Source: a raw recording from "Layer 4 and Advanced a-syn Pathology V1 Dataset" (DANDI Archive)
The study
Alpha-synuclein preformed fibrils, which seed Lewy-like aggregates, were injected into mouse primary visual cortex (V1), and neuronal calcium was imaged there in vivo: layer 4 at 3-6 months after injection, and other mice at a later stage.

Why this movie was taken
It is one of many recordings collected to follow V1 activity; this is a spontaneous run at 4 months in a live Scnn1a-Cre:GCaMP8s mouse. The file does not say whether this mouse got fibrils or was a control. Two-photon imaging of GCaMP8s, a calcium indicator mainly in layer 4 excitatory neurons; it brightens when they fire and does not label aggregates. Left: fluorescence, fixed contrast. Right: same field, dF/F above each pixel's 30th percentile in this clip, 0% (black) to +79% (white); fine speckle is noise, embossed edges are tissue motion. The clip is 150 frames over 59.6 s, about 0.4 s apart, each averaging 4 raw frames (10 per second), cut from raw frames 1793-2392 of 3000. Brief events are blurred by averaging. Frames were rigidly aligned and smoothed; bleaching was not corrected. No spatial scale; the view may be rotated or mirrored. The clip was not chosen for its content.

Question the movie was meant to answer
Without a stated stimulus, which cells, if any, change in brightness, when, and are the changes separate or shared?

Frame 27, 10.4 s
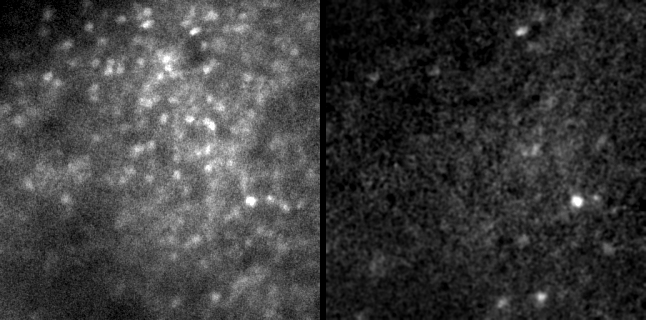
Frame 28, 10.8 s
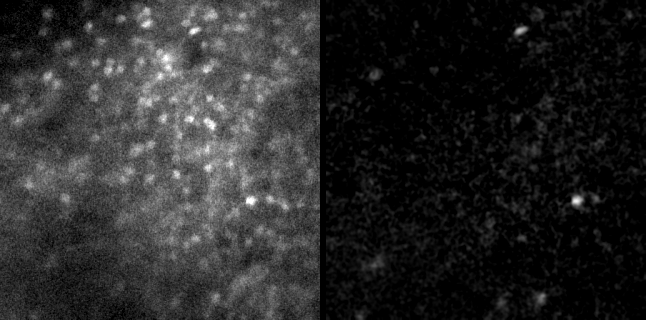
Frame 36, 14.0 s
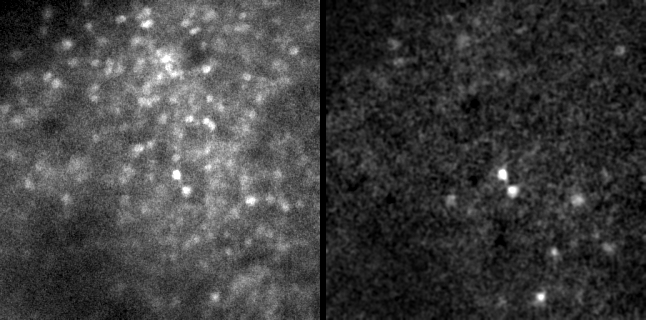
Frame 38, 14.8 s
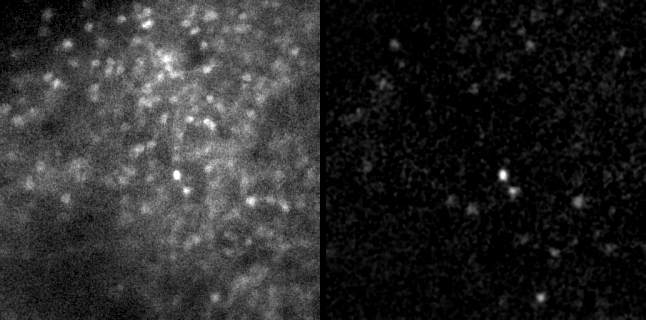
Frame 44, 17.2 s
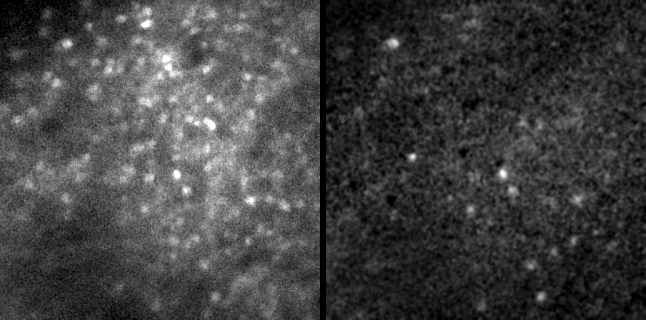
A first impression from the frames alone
Neuropil falls seem abrupt, sometimes fitting in one 0.4 s sample, for an indicator described as slow to fade. Seen: the field goes from speckled to largely dark between single samples at 10.4-10.8, 30.8-31.2, 47.2-47.6 and 52.0-52.4 s, while active somata fade over a second or more. Established: GCaMP8s fades more slowly than it rises, and thin processes clear calcium faster than somata. Unexplained: whether process clearance plus indicator unbinding can produce such complete, near-synchronous drops. Inference: either the shared activity ends very sharply, a faster rhythm of a few hertz is being under-sampled by averaging, or a brightness artifact contributes. The residues differ in place from drop to drop, which argues against a purely uniform artifact.

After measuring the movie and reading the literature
Field-wide dimming fits the calcium sensor's known speed
The background glow of the visual cortex really does dip within 0.4 s, but the four named dips are only about 12-15% of brightness, look like blackouts because the display is clipped, and 53 of 57 falls in the clip are no faster than this calcium sensor is reported to fade, with the other four borderline.

What could not be tested comes first: 10 Hz frames, laser power, behaviour and injection status were not available, so the cause is inferred.

Layer-4 excitatory cells fill the tissue between their cell bodies with labelled axons and dendrites, and this neuropil glows when many are active together. The reader saw the glow switch off between samples and asked whether jGCaMP8s could fade so fast.

The falls are seen. At the four named transitions the median field drops by about 0.12-0.15 dF/F in 0.4 s, far above row-to-row disagreement (0.0009). The blackouts are made by the projection: the right panel shows black below each pixel's 30th percentile, and its median is zero in 44 of 150 frames whatever the level between -0.060 and +0.023. Raw fluorescence ripples continuously. Averaging four raw frames cannot create falls, but it hides their true shape and any rhythm of a few hertz. The 60 s excerpt sets the floor on which all fractions depend.

Speed: the published half-decay of 200 ms leaves 25% after 0.4 s. 53 of 57 falls leave at least that; four leave 0.20-0.24. With a floor of -0.08 none is too fast; with -0.041 six are. Simulated events with tau 0.2-0.3 s match the lag-1 autocorrelation and smallest remainder but not the typical remainder (0.38 or less v 0.61), and they lean to big rises where the clip leans to big falls, 17 v 9. Slower somatic events (median 0.83) were selected for smooth tails.

Instrument: change is nearly proportional to brightness at coarse scale, which keeps a gain change alive. With pure gain injected, quiet bright somata follow with slope 1.0; with smooth neuropil, 0.12; in the data, 0.34. Raw slopes are below 1 in 28 of 28 large falls, but reach 0.71 and 0.83 in two of the fastest. Dim pixels follow at 0.66, lower than either model. Drop maps are reproducible within a drop (0.89-0.96) but differ between the seven drops tested (mean 0.28). Motion does not track brightness. A gain share up to about a quarter remains possible.

Repeat: blackouts occur in both other clips of mouse 1101 and in none of three clips from two other mice. Falls leaving under 25% number 8 of 177 in mouse 1101 and 0 of 144 elsewhere. State, depth, expression or pathology could differ; nothing chooses between them.

The nearest opened papers already give this sensor's decay and strong neuropil signal and V1 neuropil coherence. No source paper was found. The best reading is ordinary shared neuropil activity at about the sensor's known speed, sharpened by the display.

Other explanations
1. Laser or detector gain change, uniform over the field. Unlikely as the main cause (about 12%); a minor part is not excluded. For: beta v F0 r 0.95 across blocks, fractional gain mostly 0.71-1.11; in two of the fastest falls the soma slope is high (33: 0.71; 67: 0.83). Against: over the clip, quiet bright somata (892 pixels in 61 patches) follow with excess slope 0.34, where gain injected into the same data returns 1.0 and smooth neuropil 0.12; the dimmest 3% of pixels follow at 0.66 v 0.89 for gain. The raw soma slope is below 1 in 28 of 28 falls >0.06 (median 0.39, maximum 0.83). The synthetic comparison of individual falls in a check (28 of 28 below gain) shares the same clip-wide correction, so it is not 28 independent tests. Dim pixels under smooth neuropil should also follow at 0.94, so their low value (0.66) fits neither model alone; weakly labelled or non-neuronal light would explain it (inference). Drop maps: split-half r 0.89-0.96 within, mean 0.28 between over 7 drops. Row banding equals column banding (0.0089 v 0.0091). Interpolating gives a gain share of at most about a quarter.

2. Tissue motion or focus shift (about 2%). Shift step v brightness step r 0.06; similarity to the mean image barely changes across the four drops. A small axial shift is not directly measured.

3. Under-sampled rhythm of a few hertz (about 3% as the cause). Untestable at 2.5 samples/s; power falls from 0.26 to 0.12 across bands up to 1.25 Hz. Such V1 rhythms are in print (abstracts).

4. Termination faster than ordinary decay (about 3%). Supported only by the 4 borderline falls of 57.

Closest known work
Nearest: PMC10060165 (opened by passages), jGCaMP8 sensors: jGCaMP8s half-decay 200 ms in mouse brain; transients particularly rapid in axons, dendrites and spines; strong neuropil signals with jGCaMP8. Same indicator and cortex (V1). Differs: its V1 imaging is of evoked activity in L2/3 cells rather than spontaneous L4 neuropil. The same paper says jGCaMP8s decay is significantly slower than that of the other indicators tested, which is the reader's premise.

PMC5519560 (opened by passages): V1 neuropil coherent to at least 200 um, falling about 11% over that distance and dependent on brain state. Differs: OGB/GCaMP6s, L2/3, visual stimulation, no fall times seen in the passages read.

PMC5955878, PMC8018737 and PMC12894671 (abstracts only): leads, not tests.

What is left as new: only a measurement of fall sizes in spontaneous layer-4 neuropil, with no new phenomenon.

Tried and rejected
Raster-lag test (top v bottom, left v right): asymmetries inconsistent in sign between movies, so uninformative. Block-scale beta against F0 cannot separate gain from neuropil, since its intercept of about 36 units is within a possible dark-level error. Fine slope over all quiet pixels (0.64-0.66) is higher than the quiet-soma value; not used as a gain estimate because neuropil is itself textured at that scale, but it counts towards rival 1. Distance correlations for other4 failed (nan). Repeated frames excluded: smallest frame-to-frame difference 12.4 grey levels. Saturation small, 0.1% of pixels. My first claim that no fall beats the sensor's decay was withdrawn after a check.

